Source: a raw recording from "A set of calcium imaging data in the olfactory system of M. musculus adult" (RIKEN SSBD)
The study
In vivo two-photon GCaMP imaging of the adult mouse olfactory system, from sensory neurons to mitral/tufted cells, comparing activity during nasal airflow and during odors at several dilutions.

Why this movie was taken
It is one of many recordings, here an increased-airflow trial; the record also lists a benzaldehyde 1:2000 trial with the same format. It shows olfactory bulb glomeruli; that the signal is from mitral/tufted cell dendrites is inferred. GCaMP variant, genotype and airflow rates are not given. Artificial sniffing runs at one cycle per 0.6 s (inferred). Stimulus times are not recorded; onset at about 43 s is inferred from sampled trials of the series. Both panels show the same 509 x 24 µm strip (0.66 µm per pixel, enlarged 3x). Top: gray fluorescence, fixed contrast, lightly smoothed. Bottom: dF/F against the mean of 36-41 s, 4 µm blur: black no change, red +30%, yellow +80%, white +150% or more, blue -25%, cyan -50%. The 264 frames are 0.106 s apart, each the mean of 3 scans, covering 36.0 to 63.9 s of a 70 s recording. No motion or bleaching correction and no detector offset subtraction, so movement, focus drift or bleaching can also alter dF/F.

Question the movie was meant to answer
Does glomerular calcium signal change when nasal airflow is increased, and if so where, when and in which direction?

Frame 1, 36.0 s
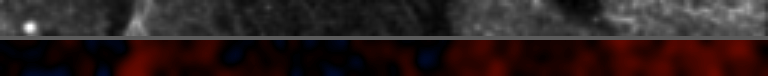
The strip cuts across several glomeruli of the olfactory bulb. In each glomerulus, axons of sensory neurons that express the same odorant receptor release glutamate onto the apical tufts of mitral and tufted cells, while local interneurons inhibit both partners. GCaMP, probably in the mitral/tufted dendrites, reports the calcium that enters with synaptic excitation and spikes. The mottled, fibrous patches fit dendritic neuropil. The dark gaps between them are probably vessels or borders filled with unlabelled cells, and the small bright round body may be a labelled soma.

Air drawn through the nose drives this circuit even without added odor: other work shows that many olfactory sensory neurons respond to mechanical pressure as well as to odorants. Stronger airflow could therefore excite some glomeruli, and could suppress others through inhibition between glomeruli.

The bulb is now in its pre-stimulus state, about 7 s before the inferred onset. Calcium is not uniform: the brightest neuropil at one end, its neighbour and a band beside a dark gap sit slightly above their 36-41 s means, by about 4-8% with small patches near 12%, while other regions stay near or slightly below theirs. This could be one phase of sniff-locked activity, which a 0.6 s cycle would produce, but a single frame cannot separate that from spontaneous activity, bleaching or slight movement.

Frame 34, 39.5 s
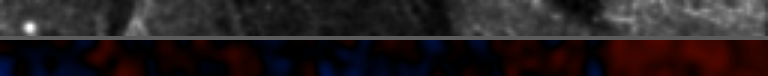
The glomeruli are already following the sniff. In all three brighter regions, mitral/tufted calcium rises and falls every 0.6 s, the inferred artificial sniff cycle, with no sustained change. The brightest neuropil swings by about 13% from trough to peak, the glomerulus beside the dark gap by about 11% and the brightest neuropil's neighbour by about 7%. At 39.5 s the brightest neuropil is near a peak, about 7% above its mean.

Each inhalation probably delivers a weak sensory volley by pressing air on mechanosensitive receptor neurons or carrying ambient odor. In other work, sensory terminals and mitral/tufted cells also lock their calcium to each sniff without added odor (PMC7378796). The neighbour peaks about 0.1 s before the other two in each cycle, so the glomeruli share one rhythm but not one exact phase.

The dim middle follows hardly at all, with swings near 2%, which argues against a movement of the whole tissue making the rhythm. Fibres and the possible soma hold their positions. This regular sniff-driven cycle is what any airflow response must exceed.

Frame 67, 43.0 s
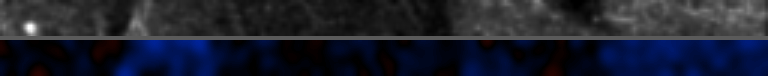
Mitral/tufted dendrites are at the low phase of another sniff cycle, not entering suppression. At 42.9 s calcium reached a trough 7-9% below the mean in all three glomeruli, and at 43.0 s it is just starting to climb, first in the brightest neuropil's neighbour. The earlier dips at 40.0 and 42.4 s were the same recurring phase.

The 0.6 s rhythm continued throughout, so nasal air kept delivering regular sensory volleys, and between them pumps and local inhibition could bring dendritic calcium down. Its strength varied from sniff to sniff: the glomerulus beside the dark gap reached about 14% above its mean at 42.0 s, its strongest cycle so far, and then barely rose on the next sniff. Variable transmitter release, inhibition left over from the stronger volley or uneven air delivery could explain that.

Fibres stay in place, and averaged over whole sniffs the regions remain within a few percent of their means. Neither excitation nor suppression by increased airflow is established.

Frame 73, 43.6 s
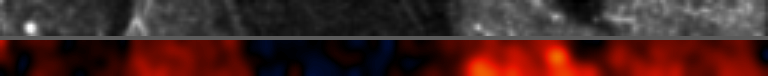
Mitral/tufted dendrites in several glomeruli are now gaining calcium together, probably the first excitation by stronger airflow. The brightest neuropil and the glomerulus beside the dark gap had passed through a small sniff peak at 43.2 s and another trough at 43.4 s. The neighbour of the brightest neuropil then rose first, at 43.5 s, while those two were still low. By 43.6 s it is about 24% above its mean, with two small spots near 50%, and the others have jumped to roughly 15% above theirs.

Such a fast rise fits a synchronized volley of sensory glutamate opening dendritic calcium channels, and it arrives when the next inhalation was due. The neighbour's lead needs no special explanation from the stimulus, because it also led by about 0.1 s in the ordinary sniffs before. Earlier sensory input or less early inhibition in this glomerulus could set that order. Its spots are probably dendrites or small cell bodies. The dim middle shows no clear change and fibres hold position, making movement a weaker explanation. Persistence over further sniffs will test the airflow link.

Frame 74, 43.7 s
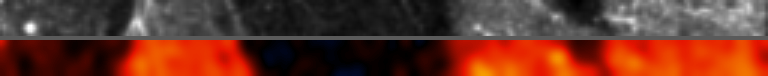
Mitral/tufted dendrites in three regions are now strongly excited, well beyond the earlier sniff cycles. In about 0.1 s, the brightest neuropil and the glomerulus beside the dark gap climbed from roughly 15% to about 40% above their means. The neighbour that rose first gained less, reaching about 38% with spots near 60%, so the later regions have caught up. They probably share one sensory volley, with the neighbour responding slightly earlier.

Calcium rises across nearly the whole width of each region, as expected if many dendrites share the same receptor input. In other studies, external tufted cells and glutamate spillover amplify strong input within a glomerulus (PMC6709216); that may be happening here.

The neuropil around the possible soma has also risen, but only by about 6%, so it may receive weak input or collect scattered light from its neighbours. The dim middle stays at baseline, and structures hold position, so selective excitation fits better than movement or a global brightness change. Neither region shows suppression. The timing supports an airflow response, but one volley could still be a single strong sniff.

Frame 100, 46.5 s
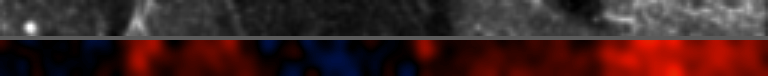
Stronger airflow is now the likelier cause, because mitral/tufted excitation recurred over five sniffs, although it is fading. In the brightest neuropil, calcium summed from volley to volley to about 80% above its mean at 44.4 s. Its peaks then fell sniff by sniff, to about 55% at 45.6 s and 45% at 46.3 s, leaving about 22% in the trough at 46.5 s.

The glomerulus beside the dark gap and the brightest neuropil's neighbour swung by 15-25% within each sniff instead. Their peaks declined from roughly 50% to 25-30% by 46.2 s, and both are now in a trough below 10%. These dendrites may clear calcium faster between volleys, or receive briefer glutamate release, than those of the brightest neuropil. The shared decline could reflect receptor adaptation, feedback inhibition of sensory terminals or adaptation within the bulb.

The quiet regions joined weakly: the neuropil around the possible soma peaked near 9%, the dim middle near 6%, both in step with the sniff, and a small process at the edge of the middle rose to about 15% by 45.1 s. Weak input or out-of-focus light from active glomeruli could produce this. The middle is now back at its mean, so there is no sign of lateral inhibition there.

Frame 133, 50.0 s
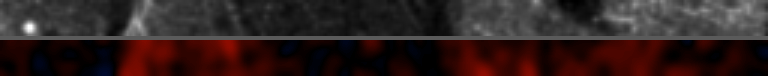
The first, largest phase of the airflow-linked excitation has ended, but every sniff still fills the mitral/tufted dendrites. Averaged over whole sniffs, calcium in the brightest neuropil fell from about 25% above its mean to near 9% by 47.5 s and about 4% now. Its swings nevertheless stayed at about 16%, slightly larger than before the stimulus. Adaptation has thus removed the standing excess while the sniff-locked volley survives, which would not be expected if the airflow had simply stopped. In other work with repeated odor, bulb output declined while sensory input stayed fairly stable (PMC8474650), so inhibition within the bulb is as plausible as receptor adaptation.

The glomerulus beside the dark gap adapted less. Its sniff average dipped to about 9% near 47.0 s, recovered to about 18% at 48.2 s and is now near 10%, with peaks of 17-27% and troughs near or slightly above baseline. The brightest neuropil's neighbour stayed about 8-13% above its mean, so both continue to receive more drive than at rest.

The dim middle is back at its mean, and the small process at its edge has largely faded.

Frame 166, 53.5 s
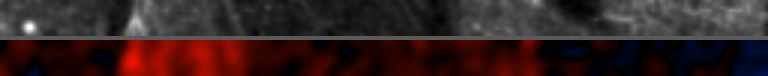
The glomeruli are in a steady, sniff-locked phase of the response. In the glomerulus beside the dark gap, mitral/tufted calcium rises to about 17-24% above its mean with each inhalation and falls almost to baseline about 0.3 s later, so its sniff average holds near 12%. The peaks are flat to slightly declining: each volley is cleared before the next, with no slow accumulation. The frame at 53.5 s catches one of these peaks.

The brightest neuropil's neighbour cycles in the same way around 7% above its mean, still peaking about 0.1 s earlier. The brightest neuropil also keeps cycling, by about 12-15%, but its average has sunk from about 3% above baseline to baseline, and its far end to about 5% below. Its sensory drive is probably still present while adaptation or inhibition continues to pull the average down; bleaching or slight tissue tilt could add to the low far end.

Fibres hold position to within about 1 µm. The difference between these glomeruli therefore probably lies in how fully each adapts to the same repeated airflow.

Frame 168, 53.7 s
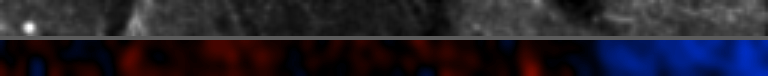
Mitral/tufted dendrites in the three glomeruli are in the falling phase of one sniff cycle. In about 0.2 s, the brightest neuropil went from near its mean to about 7% below at 53.6 s and 12% below at 53.7 s. The glomerulus beside the dark gap dropped from about 17% to 3% above its mean, and the brightest neuropil's neighbour eased from 8% to 2%, apart from one small spot.

A pause in sniff-driven glutamate release, joined by periglomerular or short-axon inhibition, would let dendrites clear calcium this fast. The fall is similar in the brightest neuropil and the glomerulus beside the gap, but it starts from different levels: in one it takes the signal below the pre-stimulus mean, in the other it only removes extra calcium. The brightest neuropil's trough is about twice as deep as those just before, so its average drive has weakened further.

The dim middle and the possible soma's surroundings changed little, which argues against uniform dimming. Fine structures shift very slightly, so a small focus change could contribute.

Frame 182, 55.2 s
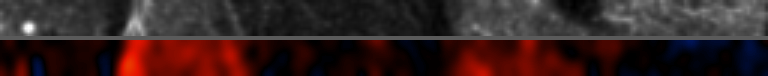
Mitral/tufted dendrites keep filling with and clearing calcium once per sniff, and the low at 53.7 s was one trough rather than sustained suppression. The glomerulus beside the dark gap peaked at about 13% above its mean at 54.0 s, 15% at 54.7 s and 16% now, falling to baseline between peaks. The spacing of 0.6 s matches the inferred sniff cycle, with each inhalation delivering a sensory volley.

The brightest neuropil cycles almost in step with it, but from about 12% below its mean up to baseline, so its average drive is reduced by inhibition or adaptation, with bleaching possible. Its swing is about the same as before the stimulus, so the volley itself still reaches these dendrites. The brightest neuropil's neighbour leads both by about 0.1 s, the same order as in earlier sniffs. A fixed difference in input timing or early inhibition could keep that order stable.

The dim middle shows only weak change. The narrow band at the gap's edge reaches about 30%; breathing-linked movement could exaggerate it, but explains the broad, bounded rises less well.

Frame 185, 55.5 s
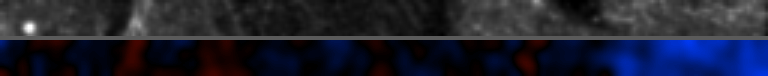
Mitral/tufted dendrites in all three active glomeruli are clearing calcium together, the falling phase of another sniff. The brightest neuropil's neighbour turned first, from about 13% above its mean at 55.2 s to 8% at 55.3 s. The glomerulus beside the dark gap held near 17% until then, fell to about 9% at 55.4 s and is at baseline by 55.5 s. The brightest neuropil followed the same course from its own lower level: near its mean until 55.3 s, about 8% below at 55.4 s and 14% below now. These two stay in step, with the neighbour ahead of both, as in earlier sniffs.

Between volleys, glutamate input probably wanes while calcium pumps and local inhibition lower dendritic calcium. The brightest neuropil can only fall below its pre-stimulus mean because that mean already contained tonic or sniff-driven calcium, which adaptation or inhibition now partly exposes. This trough is only slightly deeper than the two before it.

The dim middle and the neuropil around the possible soma dip by no more than 2%. Fibres and the soma hold position, so a small focus shift could add to the drop but poorly explains its order.

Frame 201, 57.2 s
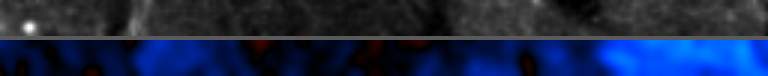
The strong drive to all three glomeruli has ended, and mitral/tufted calcium has dropped to a new, lower level. After about 55.6 s the sniff peaks fell step by step: in the glomerulus beside the dark gap from 17% to 11% at 55.8 s, baseline at 56.4 s and 5% below at 57.0 s. The neighbour sank to about 5-8% below its mean. The brightest neuropil fell furthest, to about 21% below by 56.3 s and 29% below now, and its sniff cycle is almost lost.

A drop shared by three glomeruli within two or three sniffs, about 12 s after onset, most simply marks the end of the increased airflow. A benzaldehyde trial of the same strip also changes abruptly near 55.6 s, which supports a common stimulus offset. The undershoot would follow if adaptation or inhibition built up during the stimulus outlasts it: sensory neurons may release less glutamate than before, or inhibited dendrites may hold less tonic calcium. Tonic activity need not all come from the nose, because rat bulb neurons kept their spontaneous firing when the olfactory nerve was largely blocked (PMC3166066).

Fibres hold position and the drop is too fast for bleaching, but a slight focus shift could add to it. The dim middle and the possible soma's surroundings dip by only 2-4%.

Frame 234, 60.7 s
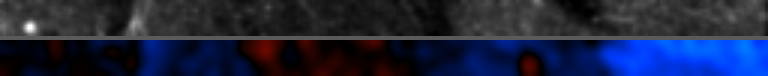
Mitral/tufted dendrites in the brightest neuropil are holding a sustained low in calcium, about 26-29% below their mean and up to about 35% in places. Their sniff swing has shrunk to about 2%, against 13% before the stimulus, so this glomerulus has lost most of its sniff-locked input as well as its tonic calcium. Receptor adaptation, presynaptic inhibition of sensory terminals or inhibition of the dendrites could each outlast the stimulus in this way.

The other two glomeruli still follow every sniff, so air is still being drawn through the nose. The glomerulus beside the dark gap swings by about 8%, between roughly 3% and 12% below its mean, and the brightest neuropil's neighbour by about 4% around 6% below. Neither has clearly recovered; single highs and lows are phases of the cycle.

The dim middle stays within about 3% of its mean, which argues against uniform bleaching and against inhibition spread over the whole bulb. A narrow band at the gap's edge stays slightly bright; a shift of under 1 µm is a likely cause. The possible soma keeps its brightness and place, making a large focus shift unlikely, although a local one could deepen the main low.

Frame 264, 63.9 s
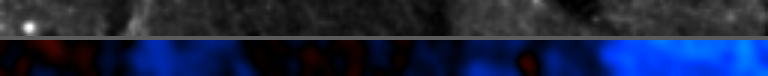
Mitral/tufted dendrites in the brightest neuropil remain low to the end of the movie, about 25-28% below their mean, but a weak sniff cycle is returning. Small peaks 0.6 s apart at 62.4, 63.0 and 63.6 s lift them by about 4-5%, more than at the start of the low but still well under the 13% swing before the stimulus. Sensory input to this glomerulus may be starting to recover from adaptation or inhibition.

The glomerulus beside the dark gap keeps its regular cycle, from about 2-3% below its mean at each peak to 11-12% below at each trough, and its average has risen by only 2%. The brightest neuropil's neighbour cycles around 4% below its mean, slightly higher than before. The dim middle stays near its mean.

Overall, airflow probably excited three glomeruli from about 43.5 to 55.6 s, with rapid adaptation in the brightest neuropil, followed by unequal lows after the stimulus. The fixed fibres and regional differences disfavour sideways movement or uniform bleaching, and focus drift would not readily produce the sniff cycle returning while the low persists.

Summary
In each glomerulus, sensory axons sharing one odorant receptor excite mitral/tufted dendrites, while local interneurons restrain both; GCaMP, probably in the dendrites, reports the balance. From 36 to 43 s three glomeruli already cycled with each 0.6 s sniff, by about 7-13%. At 43.5-43.7 s all three gained calcium almost together. The brightest neuropil rose furthest, to about 80% above its mean at 44.4 s as volleys summed; the glomerulus beside the dark gap and the brightest neuropil's neighbour peaked near 50-55%.

Sniff cycles then continued for about 12 s while the response adapted unequally. The brightest neuropil's average decayed with a time constant near 2 s, reaching baseline by about 52 s, while the glomerulus beside the gap held near 12% and the neighbour near 8%. After about 55.6 s, all three fell within two or three sniffs. The brightest neuropil stayed 25-29% low with its cycle almost gone until a weak return near 62-63 s. The other two kept cycling around 8% and 5% below their means.

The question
Yes for timing and place, with the cause inferred. Calcium rose in three glomeruli from 43.5-43.7 s, was largest at 43.8-45.1 s, and stayed raised in two until about 55.6 s. The neuropil around the possible soma and the dim middle rose by only 6-9%, so the effect was selective or partly scattered light. The 43.7 s frame shows the onset against 36.0 s. During the stimulus the direction was up; only the brightest neuropil sank slightly below baseline late on. The clear lows came after the probable offset. In a benzaldehyde trial of the same strip, activity changes abruptly at nearly the same two times, supporting a stimulus of about 12 s. Stimulus times are not recorded and this is one airflow trial, so cause is unproven. Detector offset was not subtracted, so true fractional changes may be larger.

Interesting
1. The brightest neuropil went from the largest rise to the deepest, lasting low after the probable offset, losing its sniff cycle too. Adaptation or inhibition built up during strong airflow may outlast it. In the benzaldehyde trial this region fell about 18% during the odor and rebounded within about 0.2 s of offset, so a large, fast drop here can be neural. Focus drift remains possible as a contributor. Imaging sensory terminals, with GABA-B receptors blocked, would separate input loss from dendritic inhibition.

2. Adaptation differed between glomeruli sharing the same sniffs: the brightest neuropil lost its raised average while keeping its swing, and the glomerulus beside the gap kept both. In other work bulb output adapted to repeated odor while sensory input stayed fairly stable (PMC8474650). I am confident of the difference, but not of its site. Two-color imaging of sensory axons and mitral/tufted dendrites would tell.

3. The brightest neuropil's neighbour led the other two by about 0.1 s before, during and after the stimulus, including the first strong volley. The order therefore survives a large change in drive, as a fixed input or circuit timing would give. The lag is about one frame, but it repeats over many cycles. Faster imaging aligned to recorded airflow, at varied sniff rates, would separate fixed delay from fixed phase.

